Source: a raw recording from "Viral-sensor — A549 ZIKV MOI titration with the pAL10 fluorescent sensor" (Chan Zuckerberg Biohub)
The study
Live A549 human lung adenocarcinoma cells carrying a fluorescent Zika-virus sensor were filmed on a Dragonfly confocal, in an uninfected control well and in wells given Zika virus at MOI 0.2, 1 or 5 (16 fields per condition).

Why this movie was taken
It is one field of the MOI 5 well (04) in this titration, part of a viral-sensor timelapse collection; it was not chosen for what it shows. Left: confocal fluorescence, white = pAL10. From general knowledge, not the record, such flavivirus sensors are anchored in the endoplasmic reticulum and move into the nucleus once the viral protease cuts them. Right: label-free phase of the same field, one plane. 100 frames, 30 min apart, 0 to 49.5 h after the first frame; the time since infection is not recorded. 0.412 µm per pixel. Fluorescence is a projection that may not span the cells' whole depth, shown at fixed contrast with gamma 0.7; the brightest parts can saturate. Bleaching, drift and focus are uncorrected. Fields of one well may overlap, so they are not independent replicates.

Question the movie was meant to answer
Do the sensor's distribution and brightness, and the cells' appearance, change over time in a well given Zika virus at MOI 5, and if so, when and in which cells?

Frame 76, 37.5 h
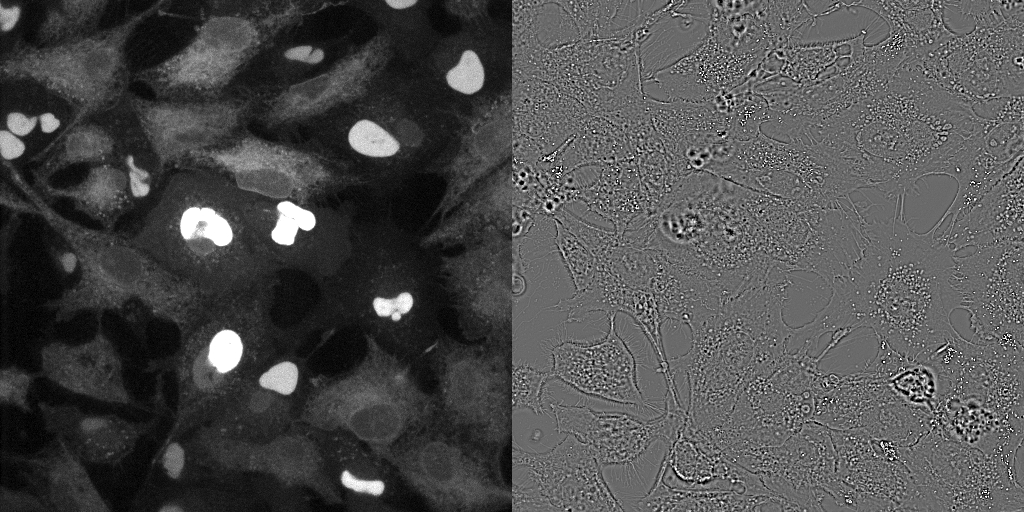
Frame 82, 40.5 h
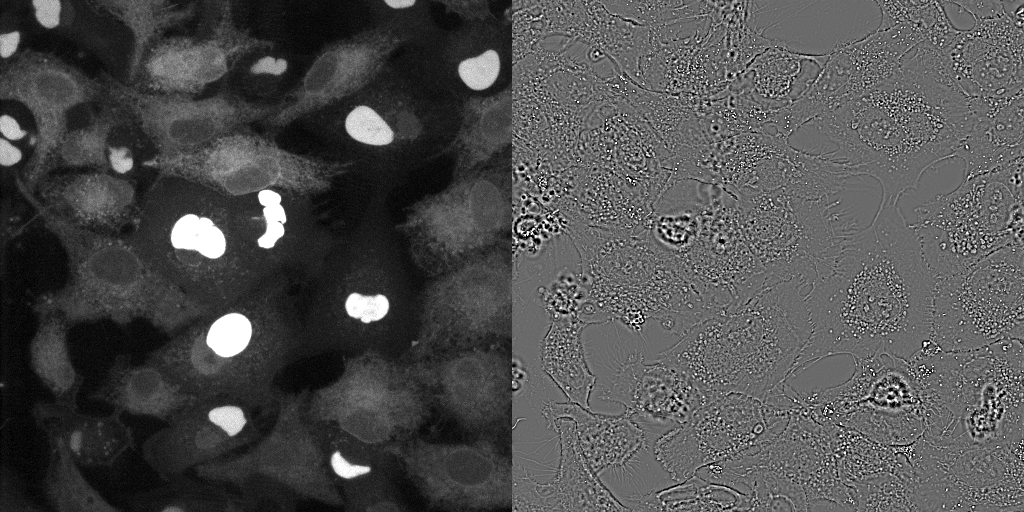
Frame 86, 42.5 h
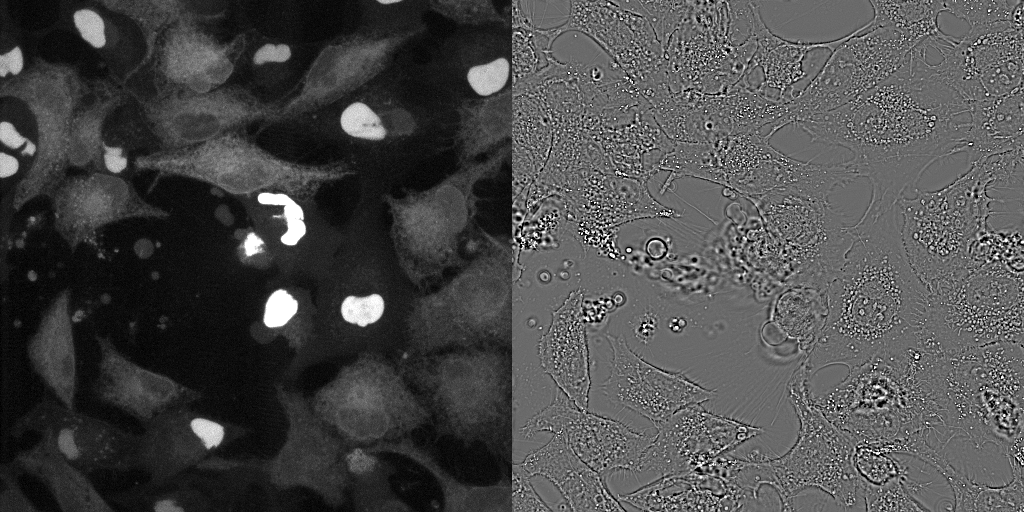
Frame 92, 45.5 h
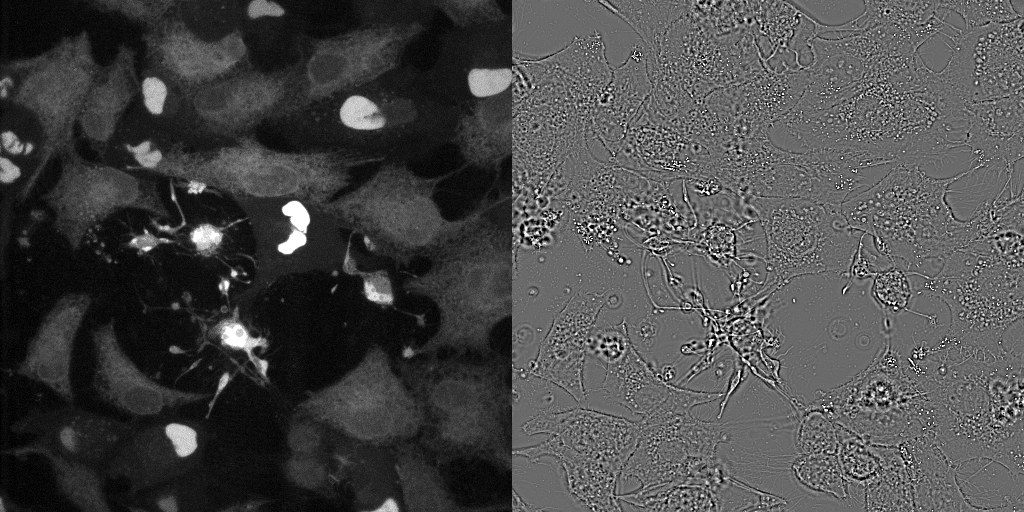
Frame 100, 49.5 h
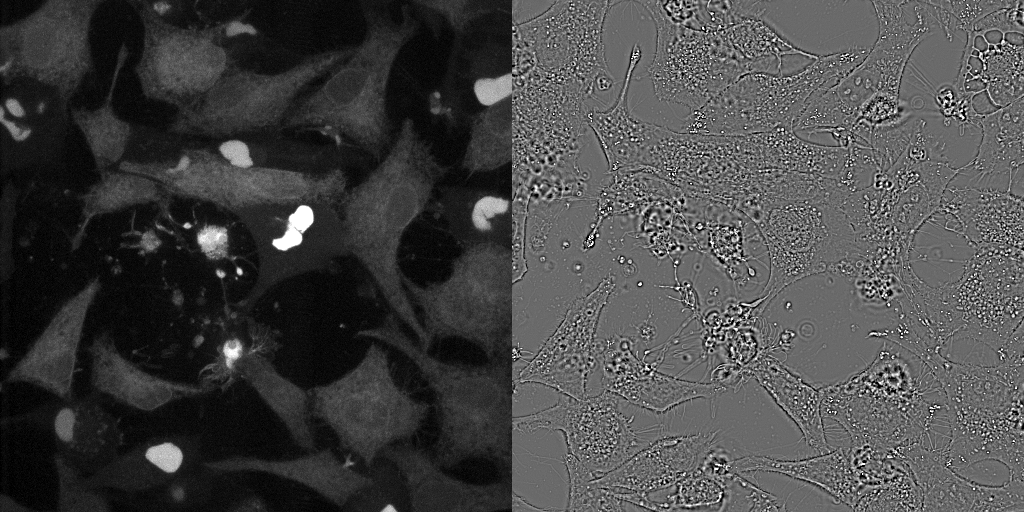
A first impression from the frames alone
Collapsed cells bear long, beaded, branching processes filled with sensor, while their cores stay bright for hours. Frames: after collapse at 42.5 h, beaded branches are seen from 43.5 h, become thicker and brighter by 45-45.5 h, and persist in part to 49.5 h. Two bodies keep bright cores for about 7 h, while other dead cells lose signal within an hour. Hollow, rimmed round vesicles lie among the branches. Established: beaded apoptopodia are described for apoptotic monocytes, but not for the epithelial cells examined in the study cited in the notes. Inference: this may be an unusual death form in an epithelial line, with membranes sealed long after collapse. Retraction fibres refilled with cytosol are the simpler alternative. Beaded processes could distribute infected-cell contents to neighbours.

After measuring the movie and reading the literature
Dying Zika-infected cell refills a leftover fibre
After some strongly infected lung cells round up and die, bright beaded arms appear around the body for hours; in the one case clear enough to follow, the arm was a thin fibre already stuck to the dish after the cell collapsed, which then filled with sensor.

Three things must be said first. No marker here reports apoptosis or membrane sealing; no uninfected death was available; and tracing each strand in the main movie to an earlier fibre was inconclusive (z 1.4-3.0 against 7.8-11.9 for a positive control).

The observation itself stands. Three strongly switched A549 cells in a Zika MOI 5 field are flat at 42.0 h, round up and bleb at 42.5-43.0 h, and leave a hole crossed by a fan of fine fibres. Beaded sensor-bright strands appear at 43.5 h, thicken by 44.5-45.5 h and partly remain at 49.5 h: 3 of 3 cells in the cluster, two of them with bright though shrinking cores for 6-7 h. Thin structure rises from 187 to 1032 units in two hours. Phase contrast in the hole rises from 16.7 to 42.1 while a live neighbour is steady, so projection or focus alone could not have produced it. Bodies do leave and re-enter the projection, which exaggerates core changes.

It is not the usual end of these cells. Of about 10 deaths I looked at closely in four MOI 5 fields of one well, 4 bore long beaded strands and about 6 left vesicles, short spikes or nothing. This is not a census.

One cell, in field_0_4_000003, is isolated enough to show how. It collapses and leaves a fan plus a thin fork-tipped tail on the dish. When the body is back, that tail fills: peak signal goes from 2.8 to 36.0 in one frame, along the same line to within 1-2 pixels (0 of 5000 random paths as good), while a nearby static fibre network does not brighten with it. So in 1 of 1 resolvable cases a beaded arm is a fibre already there after collapse, not a new outgrowth. Against this, the line lies 8 pixels from the living cell's tail, so its identity with that tail rests on the fork alone, and it is barely visible in frame 67.

I put filling of leftover fibres at 65% as the main process in the four cells, and active apoptopodia at 20%. The fibres are ordinary: live control cells leave similar ones, and the 'footprint of death' paper, the nearest I opened, describes anchored fibres and vesicles left by dying adherent cells, including influenza-infected A549 (PMC12528690). Beaded apoptopodia were reported in monocytes but not in the epithelial lines tested (PMC4490561). What may be new is only the settling back and filling, which I did not find in the parts read. Any role of Zika, or spread to neighbours, is untested. Minute-scale imaging with a membrane label, in infected and drug-killed cells, would decide.

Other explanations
1. Active outgrowth of apoptopodia, including a beaded form in an epithelial line: about 20% as the main process. For: strands follow blebbing, reach 30-48 µm, and co-locate only weakly with earlier fibres in the main movie. Against: 1 of 1 resolvable case is filling of a line already there; PMC4490561 found none in A431 or HeLa. Not excluded between 30-min frames.
2. Overlap with neighbours' processes and debris: about 10% as the main process, probable contributor (a long arc at fr 88-90 joins a spread neighbour).
3. Projection or focus: about 5% as the main cause. Bodies do leave and re-enter the projection (B at fr 87). Against: independent phase panel, stable live neighbour and stable static fibre network.
4. Virus-specific death form: untested.
5. Delivery of infected contents to neighbours: untested, no evidence either way.

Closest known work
Nearest: PMC12528690 (opened, passages and first results), 'footprint of death'. Same: adherent apoptotic cells, including virus-infected A549 (influenza A), leave anchored thin membrane and actin fibres within the old outline, which round into about 2 µm vesicles; free GFP is retained; vesicles from infected cells can carry virus. Different: influenza, with death markers. Left as new: the body settling back on its footprint and an existing fibre filling with sensor and beading, in Zika-infected cells; not described in the parts read.
PMC4490561 (opened, passages): beaded apoptopodia in apoptotic monocytes, not in neuronal, squamous or cervical epithelial lines. Same look; active outgrowth.
PMC7210108 (opened, passages): influenza-infected monocytes make beaded apoptopodia; apoptotic bodies from those cells infect A549. Different cell type.
PMC5850402 (opened, passages): Zika reporter in A549, over half of switched cells dead within 16 h of nuclear entry.
PMC12817897 (not opened, abstract only): beaded apoptopodia in influenza-infected macrophages.

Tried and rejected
Strand-by-strand registration in the main movie: inconclusive (z 1.4-3.0 fluorescence, 0.5-2.1 phase; positive control 7.8-11.9). The same whole-structure test in 000003 was also noisy (z about 1-4.5, several best offsets far away), so the claim rests on the tail trace and fork.
Matching the filled line to the living tail by position failed (8 px, p=0.19); matching it to the post-collapse line succeeded.
Footprint containment (79-89% against 75%) does not discriminate.
Raw linear intensity of the static network does rise later (0.041 at fr 69, 0.053 at 71, 0.122 at 73), apparently as a live cell moves over it, so the background-subtracted top-hat was used.
Drift estimates were unreliable. Untestable: infection dependence, apoptosis, sealing, transfer.

